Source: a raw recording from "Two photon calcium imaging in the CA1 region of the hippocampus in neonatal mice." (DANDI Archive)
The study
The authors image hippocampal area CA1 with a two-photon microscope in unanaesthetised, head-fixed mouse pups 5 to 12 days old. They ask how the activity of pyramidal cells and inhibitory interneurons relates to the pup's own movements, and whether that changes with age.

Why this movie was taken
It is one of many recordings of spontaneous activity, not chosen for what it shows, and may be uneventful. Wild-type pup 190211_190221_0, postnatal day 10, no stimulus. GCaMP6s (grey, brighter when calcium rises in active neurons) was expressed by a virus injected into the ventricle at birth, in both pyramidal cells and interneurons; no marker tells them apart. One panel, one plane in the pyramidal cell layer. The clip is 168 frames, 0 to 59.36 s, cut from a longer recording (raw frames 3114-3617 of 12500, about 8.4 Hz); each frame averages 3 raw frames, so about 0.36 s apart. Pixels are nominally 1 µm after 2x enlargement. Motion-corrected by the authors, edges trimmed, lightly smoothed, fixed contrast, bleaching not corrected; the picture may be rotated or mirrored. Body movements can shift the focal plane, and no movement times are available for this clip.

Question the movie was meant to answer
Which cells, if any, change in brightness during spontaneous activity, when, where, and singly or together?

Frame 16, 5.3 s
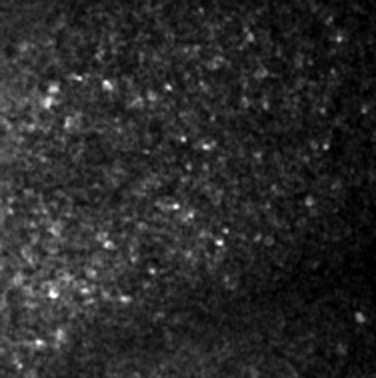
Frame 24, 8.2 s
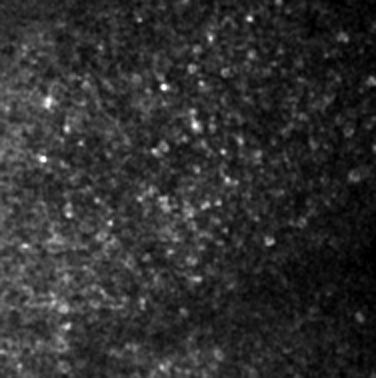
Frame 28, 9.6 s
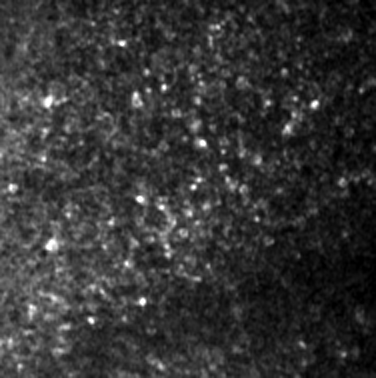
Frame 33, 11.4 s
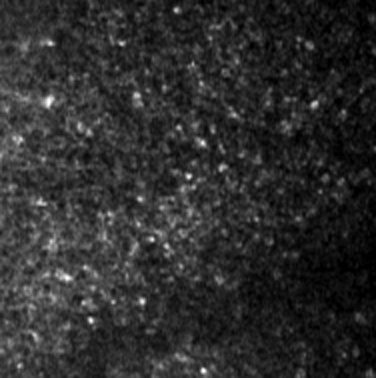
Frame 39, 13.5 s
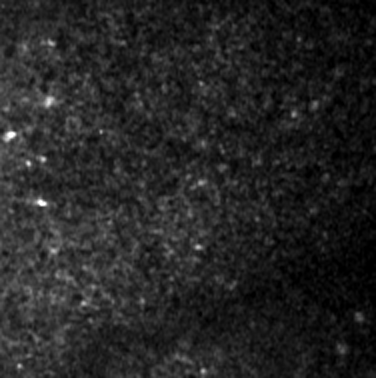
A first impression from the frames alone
The 1.4-5.3 s activity seems to be repeated in order, at a similar pace, about 46 s later. Seen: the repeat is of order as well as membership. The constellation at 1.4-3.2 s (a close pair near the persistent soma, an arc of puncta above it, a strong lower soma) is lit again at 47.3-48.3 s. A different, later set at 5.0-5.3 s is lit again at 50.1-51.9 s: an isolated lower soma, a small mid-layer cell at the edge of the close-up, one member of a touching pair, a cell near the lower edge and a distant flank cell. Early members return early and late members late, with a lag near 46 s for both sets. The two episodes then diverge: the first runs on into the 10 s wave, the second into a lull. The summary called the order only loosely preserved; matching the early and late sets separately makes it look tighter. Inference: a stored or wired sequence lasting several seconds could unfold without a stimulus at P10. It is much slower than adult sharp-wave replay, so a slow behavioural or input sequence, or repetition of the same movement, is also possible. The focal plane passing twice through the same depths could imitate it.

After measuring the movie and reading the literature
Hippocampal cell group re-fires, loosely ordered, 46 s later
In one ten-day-old mouse pup, 53 of 77 spots in the hippocampus that lit up at the start of a one-minute clip lit up again about 46 seconds later; only 22 of the 66 spots that lit up slightly later did so, no more than chance, but 19 of those 22 again came after the typical early spot.

What the idea of a stored sequence most needs cannot be tested here: repeats through the full recording, movement times and a depth marker. One test that could be run came out against it. Of the ROIs first active at about 3.6-5.7 s, only 22 of 66 returned in the later episode, no more than chance.

What does hold is the return of the early group. Fifty-three of 77 ROIs active at 0-3.4 s were active again around 47.5 s (base rate 0.37), and 33 of 46 when ROIs were kept at least 16 pixels apart. Among 36 pairs of episodes this was the only enriched pair, and the group was not enriched in the 10, 17 or 30 s waves. Onsets were fast and decays slow in both episodes.

The order claim narrows to two blocks. Of the 22 late ROIs that returned, 19 came after the median early one, a shift of about 1 s; this survives spacing ROIs, a stricter threshold and dropping ROIs that began in the first four frames. Overall rank correlation is about 0.5, the highest score among 2,013 window pairs, against a null wider than theory. Within the early block order depends on method; within the late block there is none. The gap between blocks looks shorter the second time, so a similar pace is not shown. The late cells the first reader named do repeat cleanly but are chosen from a set at chance.

A shift of focus remains possible but unlikely: one flank cell is bright in both episodes, yet ten assembly ROIs that were quiet had not brightened when it had, a small test. Averaging three frames blurs fine timing but cannot produce the repeat. The clip cuts the first episode's start.

Of five other movies, one from the same pup shows an ordered recurrence, about 23 s apart, mostly near-simultaneous and near a texture disturbance; no other pup shows a convincing one.

The nearest paper I opened, PMC9762703, reports few recurring CA1 motifs at P11 by membership, with nearly random recruitment. What remains new is coarse order in one pair of episodes in one pup. Whether shared input, a repeated movement or local wiring recruits the group is untested.

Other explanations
1. The same movement or state occurred twice and drove the same cells. This would be a cause of the recurrence rather than a denial of it. For: movement modulates CA1 at this age, though at P10 about 55% of movements are inhibiting; the same pup's other recurrence coincides with a texture disturbance. Against: no residual shift above 0.1 px and no sharp texture disturbance at 0-5 or 46-52 s, but the movie is already motion-corrected and averaged. Untested; about 20% as the whole account.

2. The focal plane passed twice through the same depth. For: a flank cell at (358,317) is bright around both episodes, dim between and changes between solid and ring-like; 123 pixels of the half-sampled image follow it at r>0.6. Against: when the flank cell was already bright (about 43-45 s), the quiet assembly ROIs had not brightened relative to others (-1.26 vs -1.15, n=10 vs 171, p=0.70); onsets are staggered with rises of about 0.7 s. That baseline test is small, and the quiet-pixel texture test is weak because that texture tracks overall brightness (r=-0.86). About 8%; not excluded.

3. Chance, chosen after looking. Membership about 3% (p=2e-9, 5e-5 spaced). Block order about 15%: it was found by eye among many possible window pairs and the empirical null is wider than the theoretical one.

4. Generic leader cells that start every burst. Against: absent in three of four other waves; the 36-44 s echo fails with spaced ROIs. About 5%.

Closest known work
PMC9762703 (opened, passages) is nearest: two-photon CA1 in vivo at P4, P11 and P18. It finds recurring activation motifs by membership in 10-frame bins; fewest at P11 (2.5 vs 5.9 and 7.0), recruitment called almost random. Same: recurring cell membership at almost this age. Left as new: only the coarse early/late order over seconds, seen in one pair of episodes; no order test in the passages read.

PMC9363116 (source, opened, passages): same data; no recurrence or order analysis found.

PMC6408330 (opened, passages): rat, reactivation at P17, ordered replay emerging P17-P32; later and sub-second, tied to exploration.

PMC11438871 (opened, passages): cites preconfigured sequences from P17 and discrete locations from P15 (Farooq and Dragoi 2019, not opened).

PMC10781645 (opened, passages): adult entorhinal minute-scale sequences, nearly whole population; differs in age and region.

PMC3689151 (search abstract only): repeated spike sequences in CA3 ex vivo.

Villette et al. 2015 (adult CA1 recurring sequences): known only as a citation.

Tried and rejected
Missing tests that cannot be run here: template search through the full 12,500 frames; alignment to movement (no times); true depth tracking (no calcium-independent channel). These are what the stored-sequence reading needs.

Run and against the reading: late-set membership (chance at both thresholds, all ROIs and spaced); order within blocks; pace; 36-44 s echo (fails with spaced ROIs); other lags with comparable membership z; flank cell co-varying with many pixels; texture depth test shown to be weak.

Excerpting and averaging: the clip starts during or just before the first episode, so its beginning and earliest onsets are cut. Excluding ROIs with onset in the first four frames keeps the result (25 of 37 and 15 of 21 early return; block shift 0.79 and 0.84 s, p=0.003). Averaging three raw frames limits onset precision to about 0.36 s, which may hide order inside the early block but cannot create a 1 s block shift or a match 46 s apart. One plane, no projection, so no depth-stacking artefact. Fixed contrast, 0.04% of pixels saturated; no duplicated frames (r 0.51, not 1). Residual shift <=0.1 px. Onset order has no clear spatial gradient, |rho| <=0.20.

Error found on checking: the block-shift p values printed in a check used a mis-indexed shuffle and are discarded; a check replaces them.

